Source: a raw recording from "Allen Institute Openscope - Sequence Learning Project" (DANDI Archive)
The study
Head-fixed mice on a running wheel passively watch three 2 s natural movie clips (A, B, C) while two-photon calcium imaging covers four visual cortical areas, before and after training on the fixed sequence A-B-C. It asks whether cortical neurons come to predict a learned sequence, and whether this is common to several areas.

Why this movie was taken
It is one excerpt of many, not chosen for its content, 33 min into a random-order session with no earlier training on record. Awake male mouse 695164, 136 days old (Cux2-CreERT2;Camk2a-tTA;Ai93), has GCaMP6f in upper-layer excitatory neurons, brighter when a cell fires. One plane of anteromedial visual cortex (AM), 167 µm deep. Left: fluorescence, fixed contrast. Right: dF/F against each pixel's median in this clip, black 0% to white +36%; flickering speckle is noise. 142 frames over 59.32 s, about 0.42 s apart, each averaging 4 raw frames; 1.21 µm per pixel. Smoothed; motion-corrected by the authors; no bleaching correction. Stimuli are back to back: grey dominates 0.8-14.8 s and is continuous 22.8-30.8 s; A runs 16.8-22.8 s; mostly clips follow from 30.8 s, with grey at 34.8 and 56.8 s. The mouse runs throughout (3 s means 10-27 cm/s).

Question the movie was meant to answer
Which cells change in fluorescence, when, and does this bear any relation to the clips, grey screen or running?

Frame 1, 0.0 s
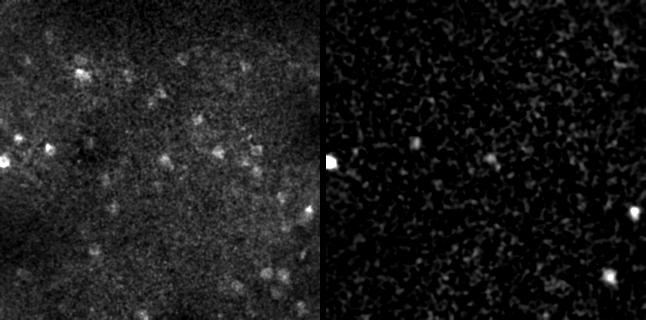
Excitatory pyramidal neurons in the upper layers of anteromedial cortex, a higher visual area, are sparsely active as the excerpt opens. These cells receive input from primary visual cortex, thalamus and other cortical areas, and running and arousal can change their gain. When one fires, calcium enters through voltage-gated channels and binds GCaMP6f, which brightens within roughly a tenth of a second and fades over several tenths or more, so the signal reports recent bursts better than single spikes. The experiment asks whether such cells follow the clips, grey screen or running, and eventually whether training makes them anticipate a sequence. With no earlier training on record and random order, this session is a baseline.

About two dozen somata stand out from dim neuropil, some as rings because the indicator is largely kept out of the nucleus. Only three are strongly above their own median, two at opposite edges of the field and one in a small cluster whose neighbours stay quiet; two more are weakly raised. Several bright somata show no dF/F rise, so their brightness probably reflects indicator level or resting calcium. The mouse is running, yet most visible cells are near baseline. One frame cannot show when these transients began or link them to a stimulus.

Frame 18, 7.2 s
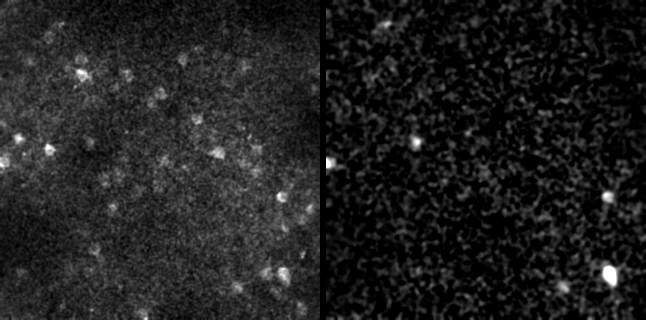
Pyramidal neurons in AM fire in two different settings here: single cells burst during grey, then several fire together as clip A starts. All five cells raised at the opening are at baseline by 1.3 s, fast enough for GCaMP6f to shed calcium once spiking stopped. The quiet that follows, just after clip A gives way to grey at 0.8 s, ends at 3.8 s, when the clustered cell bursts very strongly, with dF/F near 90%. It is still high at 4.2 s, dips, and bursts again at 5.0 s together with a soma at the upper edge; both are down by 5.9-6.3 s. Grey fills the screen from 0.8 to 6.8 s, so these bursts are not clip-driven and are probably spontaneous.

At 7.2 s, about 0.4 s into clip A, the clustered cell fires again with the left-edge cell, the dim cell to its right and a soma near the right edge that had been quiet. The left-edge and dim cells were also raised at the opening, when clip A was on. Surrounding neuropil rises too, which fits shared visual input. One onset cannot prove a clip response, and running was continuous, so it does not explain either change.

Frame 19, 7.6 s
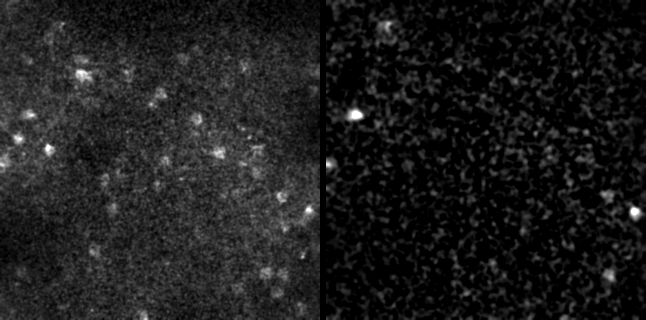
Firing passes from one small set of pyramidal neurons to another within a single 0.42 s step, early in clip A. The clustered cell, the strongest at 7.2 s, falls to less than a third of that, and the soma above it near the right edge halves. The dim cell near the left edge returns almost to baseline, while the left-edge cell stays raised. The first bursts have probably ended, with the residues being GCaMP6f still releasing calcium. Meanwhile the right-edge cell, active at the opening, brightens strongly, as does a soma near the left edge that was barely visible before. Motion cannot explain these two, because nearby bright somata keep their dF/F near baseline.

The cells are therefore not driven together by one common burst. Clip A began at 6.8 s, so they could be responding to different moments in it: the first set at about 0.4 s, these two at about 0.8 s. Staggered spontaneous firing would look the same in one showing, and repeats of the clip are needed to decide. Running is unlikely to select individual cells this quickly, though it may still set their gain.

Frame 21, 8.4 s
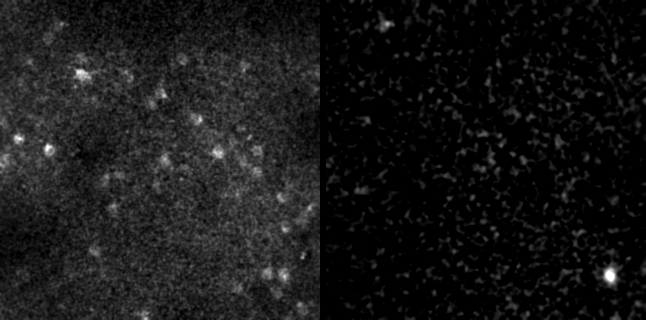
The clustered cell fires again while the other active pyramidal neurons fall silent, so by 8.4 s activity has narrowed to essentially one soma. Its dF/F rises modestly by 8.0 s and strongly by 8.4 s while its immediate neighbour stays flat, so the drive is specific to this cell. Its residue at 7.6 s was a trough between two bursts, as it was between its two bursts during grey at 3.8 and 5.0 s.

The soma near the left edge flashes for one sample and is gone by 8.0 s, suggesting a short burst. The right-edge and left-edge cells stay raised through 8.0 s, then drop to baseline. Nearby bright somata persist, arguing against the plane shifting.

Neuropil dF/F also falls steadily from its peak at 7.2 s, so shared input has waned, although clip A runs on until 8.8 s. A transient response to the clip's onset followed by cell-specific responses fits this order. The clustered cell is the exception: it burst in the same paired way with no clip on screen, so its firing now need not be visual.

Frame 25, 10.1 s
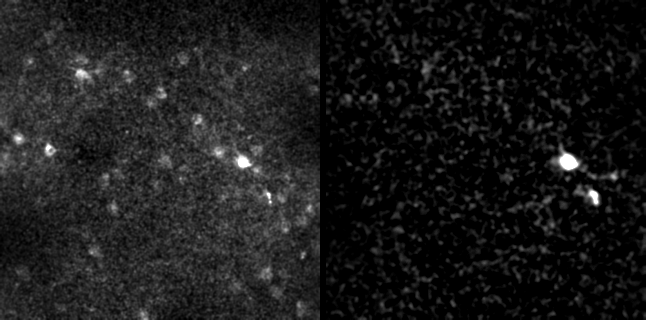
A new pyramidal neuron starts to fire hard as the clustered cell falls silent, so activity again passes between individual cells. The clustered cell drops from strong dF/F to near baseline by 8.8 s, consistent with spiking having stopped and GCaMP6f releasing its calcium quickly. Little else is active until about 9.3 s, apart from a central soma that rises from 8.8 s, peaks at 9.3 s and is gone by 10.1 s.

The new soma, right of centre, was quiet at 9.3 s, bright at 9.7 s and brighter still at 10.1 s, suggesting sustained or repeated bursting. A short process above it lights up too, probably a proximal dendrite filling with calcium. A smaller, beaded structure about 50 µm away rises at 9.3 s, one sample before the soma, and stays strong. Its shape suggests a dendrite, and its earlier start suggests that it belongs to another neuron or has local drive, perhaps with shared input.

Neighbouring somata stay flat, so this is selective drive. Clip A ended at 8.8 s and grey is on screen throughout, so this firing is spontaneous or follows the clip's disappearance.

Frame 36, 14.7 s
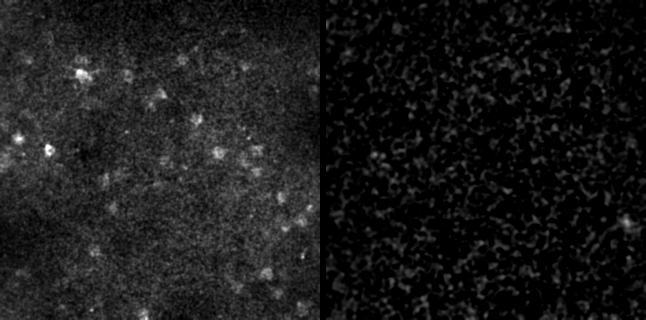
Clip A returns at 10.8 s and the pyramidal neurons that fired in its previous showing fire again in nearly the same order, before the network goes quiet in grey. The dim cell in the left part of the field, active at 7.2 s, fires at 10.9 s. The left-edge cell and the soma near it rise weakly at 11.4 s, and the right-edge cell is bright at 11.8 s, 1.0 s after onset, as it was 0.8 s after the onset at 6.8 s. This repeat favours responses to particular moments of clip A over spontaneous firing, although the clustered cell, which also fired then, now stays silent.

Meanwhile the strongly bursting soma has lost nearly all its dF/F rise by 10.9 s, so its spiking had probably stopped soon after 10.1 s. The beaded structure dims more slowly and is still raised at 11.4 s. Thin dendrites usually clear calcium at least as fast as somata, so this lag favours a separate neuron or local continued activity.

Grey begins at 12.8 s. Only a bottom-edge soma fires clearly, at 13.5 s, with a weak upper cell beside it in time, and a small structure near the right edge rises weakly at 14.7 s.

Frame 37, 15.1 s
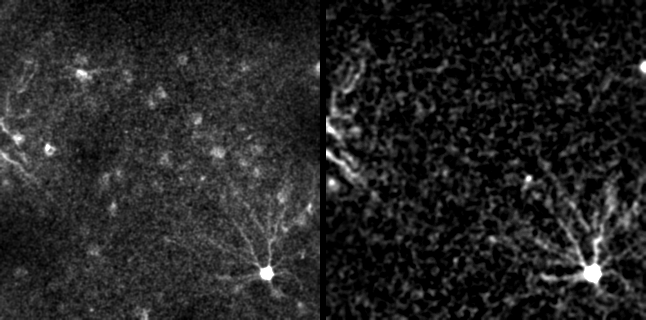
A few pyramidal neurons break the silence together about 0.3 s after clip C replaces grey, one of them with a burst strong enough to raise calcium throughout its visible dendritic tree. Its soma, at the lower right beside the clustered cell, is dim and without a dF/F rise at 14.7 s and exceeds the display range by 15.1 s, while several thin branches fan out from it. Back-propagating action potentials opening dendritic calcium channels probably explain this, though local dendritic spikes could contribute. Because the plane cuts across the cortical column, these are probably basal or oblique dendrites. At the opposite edge, branches converging from outside the field light up, probably belonging to an unseen neuron, and a soma at the upper right edge brightens too. Neuropil rises across the field, as it did when clip A began at 6.8 s, which fits shared visual input.

Most persistent somata stay flat, so this is neither a whole-network burst nor a plane shift. None of the cells that fired early in clip A joins strongly, so different clips seem to recruit different neurons.

Cortical visual latency is short enough for an onset response to clip C, but a single showing cannot exclude spontaneous co-firing.

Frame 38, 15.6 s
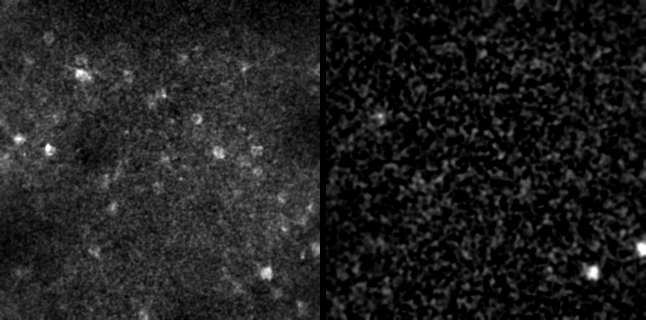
The pyramidal neuron's dendrite-wide calcium signal collapses within one 0.42 s sample, while its soma stays clearly raised, though smaller and dimmer than at 15.1 s. Its intense burst has probably ended or weakened. Thin dendrites have a high surface-to-volume ratio, so pumps and exchangers usually clear their calcium faster than the soma's. Their weaker signal would also sink into noise sooner. The soma could be decaying or still firing at a lower rate.

The branches at the opposite edge and the upper right-edge soma also return to near baseline, so these cells shared a brief burst. Meanwhile a right-edge soma close to the bursting neuron, nearly flat at 15.1 s, now fires strongly, and a cell in the upper left rises weakly. Persistent somata remain visible, so a large focal shift is unlikely.

Clip C has been playing since 14.8 s, so a brief joint response at its onset followed by a cell firing about 0.8 s in fits visual onset and then later clip content, much as different cells took turns in clip A. One showing cannot separate this from staggered spontaneous firing.

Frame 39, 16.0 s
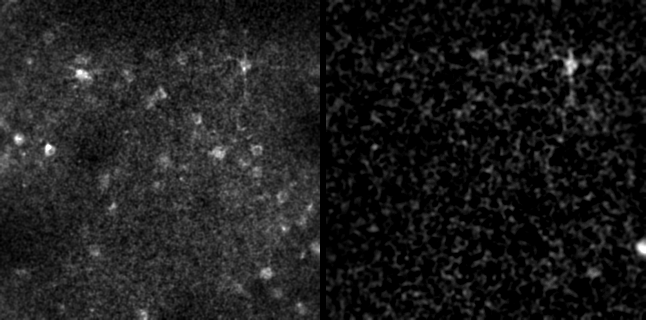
Firing passes to another pyramidal neuron, in the upper right of the field, just as the neuron with the dendrite-wide burst shuts down. The new cell's star-shaped body was already visible at 15.6 s without a clear dF/F rise. By 16.0 s its body and the thin processes running above and below it are raised, so calcium has probably spread into proximal dendrites as action potentials back-propagated. The signal is strongest at the body and fades along the branches, and nearby persistent somata stay flat, which argues against a plane shift.

The earlier burster keeps only a weak residue, so its raised soma at 15.6 s was probably mostly decaying calcium. Its right-edge neighbour stays strongly raised, suggesting continued firing or a larger calcium load. The weak upper-left rise is gone, while another faint one appears in the upper field.

Clip C is still playing, now about 1.2 s in. The order so far, dendrite-wide burst at 0.3 s, right-edge soma at 0.8 s and star-shaped cell at 1.2 s, would fit neurons tuned to successive moments of the clip. Whether it does can be judged only if the order returns when clip C is shown again.

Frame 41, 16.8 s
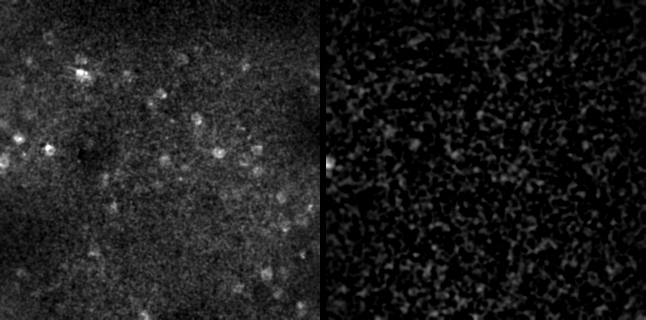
The neurons recruited by clip C fall silent as it ends, and the left-edge cell fires as clip A begins. The star-shaped neuron loses the dF/F rise in its body and processes by 16.4 s, although its dim soma remains visible. Its burst was therefore probably short, with little calcium left to clear. The right-edge soma falls from strong to a faint residue at 16.4 s and is at baseline by 16.8 s. This fits decay after its spiking stopped, so a large calcium load carried over from 15.6 s remains possible, but sustained firing beyond 16.0 s is unlikely.

The left-edge soma is flat at 16.4 s and raised by about 20% in the 16.8 s sample, and its ring stands out while its bright neighbours stay flat. That sample averages about 0.4 s around the onset of clip A, and visual latency is short enough for a response within it. The same cell was active in clip A at the opening, at 7.2 s and weakly at 11.4 s, and was silent in grey and in clip C, so a response to the clip's first moments is now more likely than spontaneous firing. Neuropil rises slightly as well.

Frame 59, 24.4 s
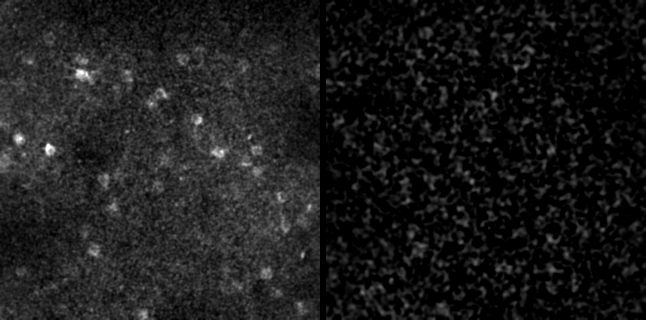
The left-edge neuron fires in each of three consecutive showings of clip A, and the visible network falls silent soon after grey returns at 22.8 s. It is strongly raised from 16.8 to 17.7 s and back at baseline by 18.5 s, raised again from 18.9 to 20.2 s, and only faintly at about 21.5 s. The right-edge cell rises about 1 s into each showing, faintly at 17.7 s and more clearly at 19.8 and 21.9 s, the delay it had at 7.6 and 11.8 s. Two cells therefore follow clip A at different delays, with strength varying between showings, as adaptation, arousal or chance could cause.

Other activity does not repeat. The beaded structure seen near 10 s exceeds the display range from 19.4 to 20.6 s, which GCaMP6f decay alone would not allow, so it was probably driven repeatedly; it is flat in the first and third showings and was active in grey before. An upper-right soma, the clustered cell, a central soma and a bottom-edge soma each fire briefly around 20.6-21.0 s.

Quiet from 23.1 to 24.4 s fits loss of visual drive. Running continues throughout, so it does not explain the difference.

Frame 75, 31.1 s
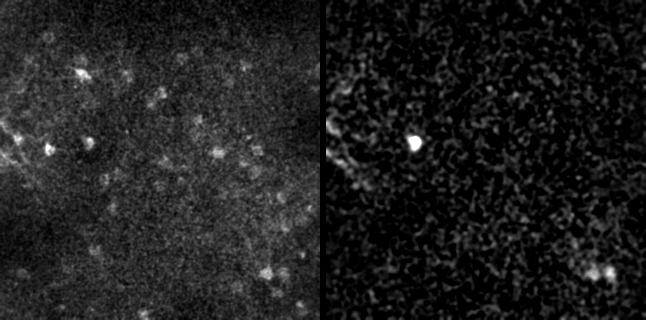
A few sources fire through the unbroken grey screen, then a familiar group fires together just after clip B begins. The silence at 24.4 s lasts through 25.7 s. The beaded structure is then bright from 26.1 to 28.2 s, too long for one short burst given how fast other cells cleared, so it was probably driven repeatedly. An upper-edge soma, the one that fired in grey at 5.0 s, bursts strongly at 27.3 s together with the clustered cell, and again at 29.4-30.3 s. A soma at left rises weakly at 29.0-29.4 s. With no clip on screen, these events are not clip-driven; these three sources had fired in grey before.

By 31.1 s, 0.3 s after clip B begins, the dim left soma that fired as clip A followed grey at 7.2 and 10.9 s is strongly raised. The lower-right burster and the clustered cell beside it rise too, as do the branches at the left edge, and neuropil brightens. The burster and the left-edge branches also fired together 0.3 s into clip C at 15.1 s. This repeat favours a visual onset response shared across clips in some cells, though two coincidences are not proof.

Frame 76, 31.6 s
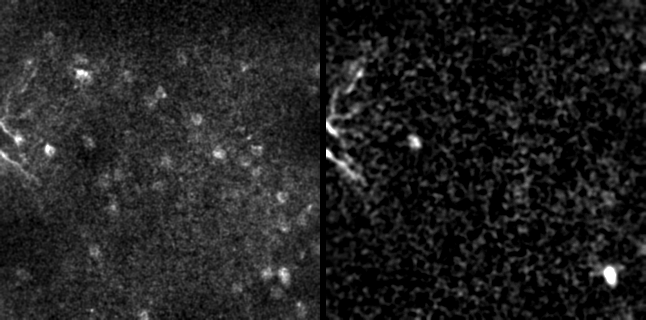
The unseen neuron beyond the left edge drives calcium further through its dendrites, while the cells that fired beside it at 31.1 s go separate ways. Its two thick branches brighten, and finer branches running upward, at most faint before, now stand out and converge on the same stretch of the edge. That supports one parent neuron for most of them. Further spikes back-propagating into the dendrites are the likeliest cause, since this signal collapsed within one sample after 15.1 s; local dendritic spikes could add to it.

The dim left soma drops from beyond the display range to less than half its peak, so its burst has probably ended. At the lower right, the neuron that burst through its dendrites at 15.1 s returns to near baseline, while the clustered cell beside it climbs strongly, so adjacent cells stop sharing activity. The upper right-edge soma seen at 15.1 s also brightens moderately.

Brief joint firing followed by divergence, about 0.8 s into clip B, fits clip onset and then cell-specific responses to its content. The clustered cell is weak evidence for this, because it has also burst during grey.

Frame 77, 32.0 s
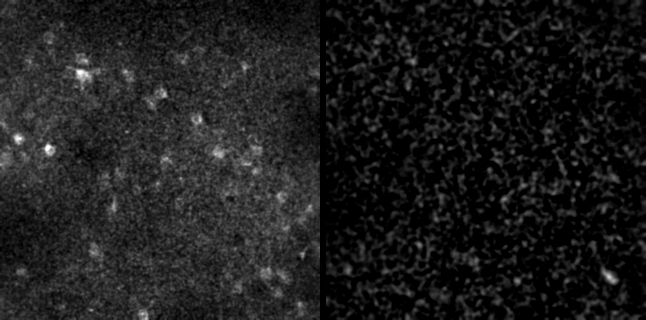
The active pyramidal neurons shut down almost together, so the firing that followed the end of grey lasted about a second at most. The unseen neuron's dendrites lose their whole calcium signal within one 0.42 s sample, thick and fine branches alike, much as they did after 15.1 s. This fits spiking that stopped soon after 31.6 s, followed by rapid clearance through the dendritic membrane, though here the branches had stayed raised for two samples rather than one. The dim left soma's residue is gone, and the clustered cell falls from beyond the display range to a weak remnant, so its later burst was also brief.

Many persistent somata stay visible in place, so a focal shift is unlikely to explain the fall.

Clip B, which began at 30.8 s, is still playing. Ongoing visual drive and running therefore do not keep these cells active, which favours a transient onset response or brief content-specific firing, with a short spontaneous event still possible.

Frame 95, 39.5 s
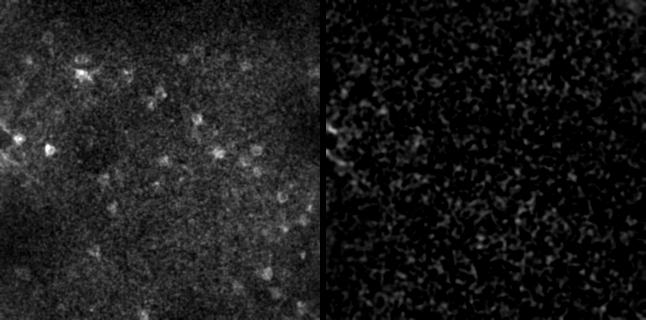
AM neurons replay two clip-specific orders of firing, one for clip C and one for clip A. The right-edge cell fires at 32.8 s as clip B ends. In clip C, from 32.8 s, the unseen left-edge neuron's branches rise at 33.2 s, a right-edge soma lower down fires at 33.7 s, and the star-shaped cell fires at 34.1 s with its processes. The same three followed the clip C onset at 14.8 s at nearly the same delays, about 0.4, 0.9 and 1.3 s, although the lower-right burster barely takes part now. The clustered cell fires at 34.9 s, near the start of grey, and the network is then quiet.

In clip A, from 36.8 s, the dim left soma fires at 37.0 s with the left-edge cell. The left-edge cell and the soma near it peak at 37.4 s, and the right-edge cell at 37.9 s, repeating the order seen from 7.2 to 8.0 s.

Both sequences are too similar to earlier ones for chance co-firing to be likely, so these cells probably respond to particular moments of a clip. By 39.5 s, 0.7 s into clip B, the left-edge branches are raised again but weakly.

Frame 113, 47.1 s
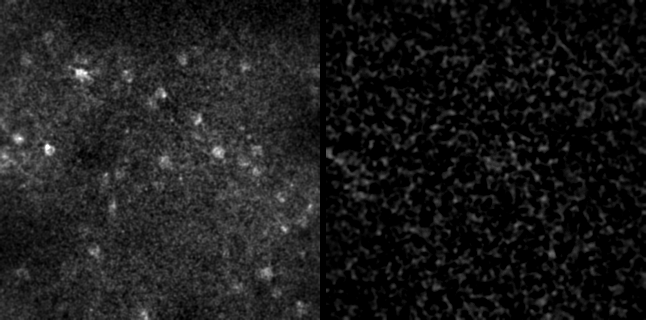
Three pyramidal neurons dominate this stretch, two tied to clip A and one to clip C. In clip A from 40.8 s, the left-edge cell is raised from 41.2 to 42.1 s, and the right-edge cell, already firing as clip B ended, peaks at 41.7 s. In clip A from 44.8 s, the left-edge cell is barely raised but the right-edge cell peaks at 45.9 s. Both right-edge peaks fall 0.9-1.1 s after onset, its delay in earlier showings. It is less selective than the left-edge cell, because it also rises at 40.8 and 44.6 s, as the previous clip is ending.

In clip C from 42.8 s, the lower right-edge soma fires at 43.8 s, 1.0 s after onset, its third showing in a row. The left-edge branches and the star-shaped cell, which joined it before, stay quiet, so their responses are less reliable.

A bottom-edge soma fires near 40.4 s, and at 44.6 s a structure at the lower-left corner brightens for one sample, probably part of another neuron lying mostly outside the field; neither is tied to a clip here. At 47.1 s, 0.3 s into clip B, the left-edge branches are only weakly and diffusely raised.

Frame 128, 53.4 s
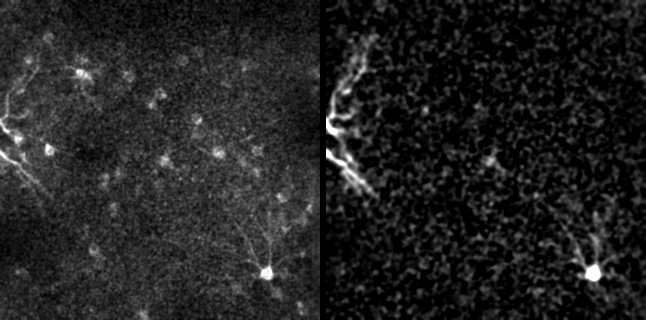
The unseen left-edge neuron and the lower-right burster fire together at 53.4 s, 0.6 s into clip B. In both, calcium fills the dendrites: branches at the left edge saturate near the parent neuron and extend far up and down, while thin processes fan out from the lower-right soma. Back-propagating spikes are the likeliest cause. Neighbouring somata stay flat. This pair also fired together at 15.1 s in clip C and at 31.1 s in clip B, so they may share input.

Before this the network is sparse but not silent. The right-edge cell fires at 48.8 s as clip B ends, as it did at 32.8 s. The two clip C showings from 48.8 and 50.8 s each bring the lower right-edge soma up, at 49.6 and 51.7 s, about 0.9 s after onset, so it has now followed all five complete showings of clip C and no other stimulus comparably. The star-shaped cell is faint at 51.7 s only.

The left-edge branches rise weakly at 49.2 s but not at 51.3 s, and a central soma flickers. The unseen neuron's early responses thus come only in some showings of B and C, and not in A. Running does not explain the pattern.

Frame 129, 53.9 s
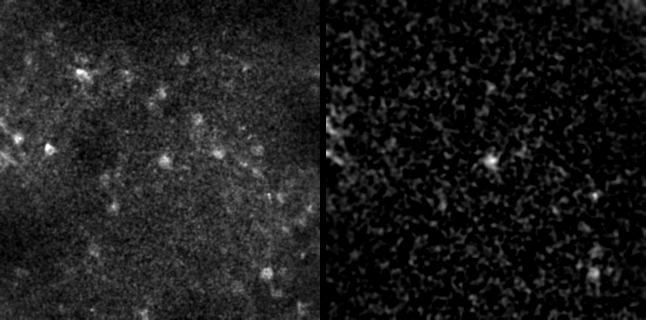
The two co-active neurons stop bursting together, while a central pyramidal neuron that was only weakly raised becomes the clearest active cell. Calcium leaves the finer, more distant left-edge branches within one 0.42 s sample, but short stretches of the thick branches nearest the unseen parent stay raised. This fits membrane extrusion, because thicker dendrites have less surface per volume and usually clear more slowly, although their larger starting signal would also outlast the noise. The lower-right soma falls from beyond the display range to about a third of its peak and its processes lose most of their signal, so its burst was probably over soon after 53.4 s.

The central soma's rise is modest but grows while the others decay, so it probably fired later or longer. The beaded structure also begins to brighten. Persistent somata stay in place, arguing against a plane shift. Clip B is still playing, about 1 s in, so this again resembles brief early responses followed by a later-firing cell. The central soma did not fire this way in the earlier showings of clip B, however, so spontaneous firing is at least as likely for it.

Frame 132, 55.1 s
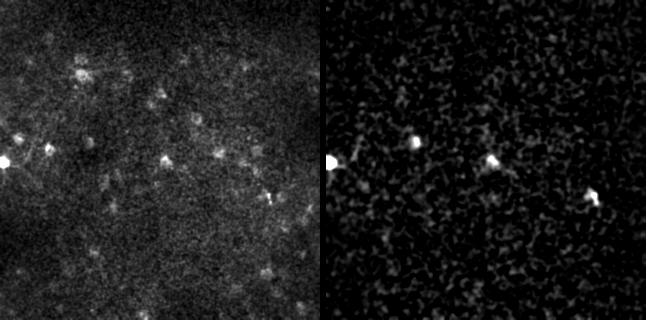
Activity moves from brief, dendrite-wide bursts to a mix of sustained cells and cells that respond to clip A. The central pyramidal neuron's signal strengthens through 54.7 s and remains strong at 55.1 s. GCaMP6f decay cannot produce that rise, so it probably kept spiking. The lower-right soma and left-edge branches are down by 54.3 s.

The beaded structure at right, active near 10, 20 and 27 s, brightens from 53.9 s. No nearby soma rises with it now, which supports it belonging to another neuron or being driven locally.

The left-edge soma rises in the sample that spans the change to clip A at 54.8 s and exceeds the display range by 55.1 s, with calcium apparently entering short processes. It has risen in every showing of clip A so far and in no other stimulus. The branches active at 53.4 s stay quiet, so it is a different cell from their unseen parent, which fires in B and C. The dim left soma also lights up at 55.1 s, 0.3 s after onset, as it did when clip A followed grey.

The central cell and beaded structure began earlier and span the change, so clip A does not explain them.

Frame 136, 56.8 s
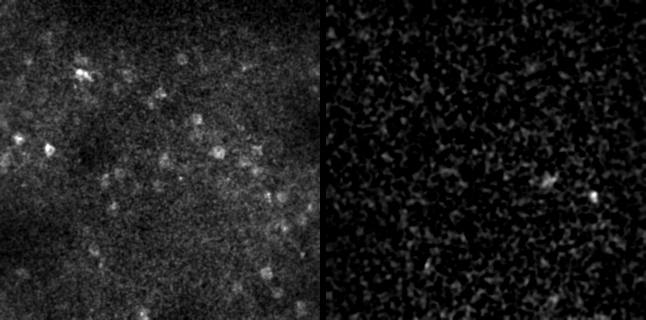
Most active neurons wind down before clip A gives way to grey at 56.8 s, so loss of visual drive cannot explain most of the fall. The dim left soma is nearly at baseline by 55.5 s, consistent with one short burst soon after the clip began. The left-edge soma loses the signal in its processes by then but stays beyond the display range through 56.0 s, then drops to a weak residue at 56.4 s. That abrupt fall suggests it kept spiking until about 56.0 s, though clipping could hide earlier decay. The right-edge cell rises at 56.0 s, 1.2 s into the clip and close to its usual delay.

The central soma fades gradually from 56.0 s. As it does, a neighbour just below fires for one sample, and a faint, irregular structure right of centre rises and lingers.

The beaded structure dims late and remains raised at 56.8 s. The soma that fired with it near 10 s lies about 30 µm from the irregular structure and stays flat throughout, so the beads can be active for three seconds without it. That favours separate neurons, or local dendritic drive.

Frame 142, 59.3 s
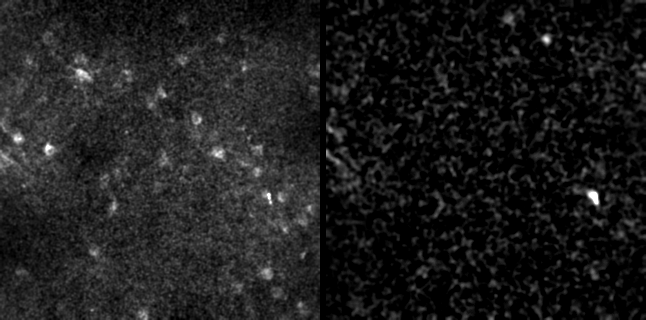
The visible network is almost silent by 57.6 s, 0.8 s into grey, then restarts cell by cell. The beaded structure has nearly lost its calcium and the structure right of centre has faded. Two adjacent right-edge structures, probably a soma and a neighbour or process, rise at 58.1 s and peak at 58.5 s. Grey lasts until 58.8 s, so these bursts are spontaneous or delayed rather than clip-driven.

As they fade at 58.9 s, the upper-edge soma, faintly raised beforehand in grey, exceeds the display range. It has otherwise burst only in grey, so the start of clip C need not explain it. It dims by 59.3 s as another soma nearby fires. The beads also refire strongly with no neighbouring soma active.

The left-edge branches rise weakly at 58.9 and 59.3 s, 0.1-0.5 s into clip C, as at 15.1 and 33.2 s. The clip C cell at the lower right edge is still silent, but it usually fires about 0.9 s in and the excerpt ends before that.

Across the excerpt, a few cells therefore follow particular moments of a clip, while others fire regardless of it. Continuous running explains neither pauses nor bursts.

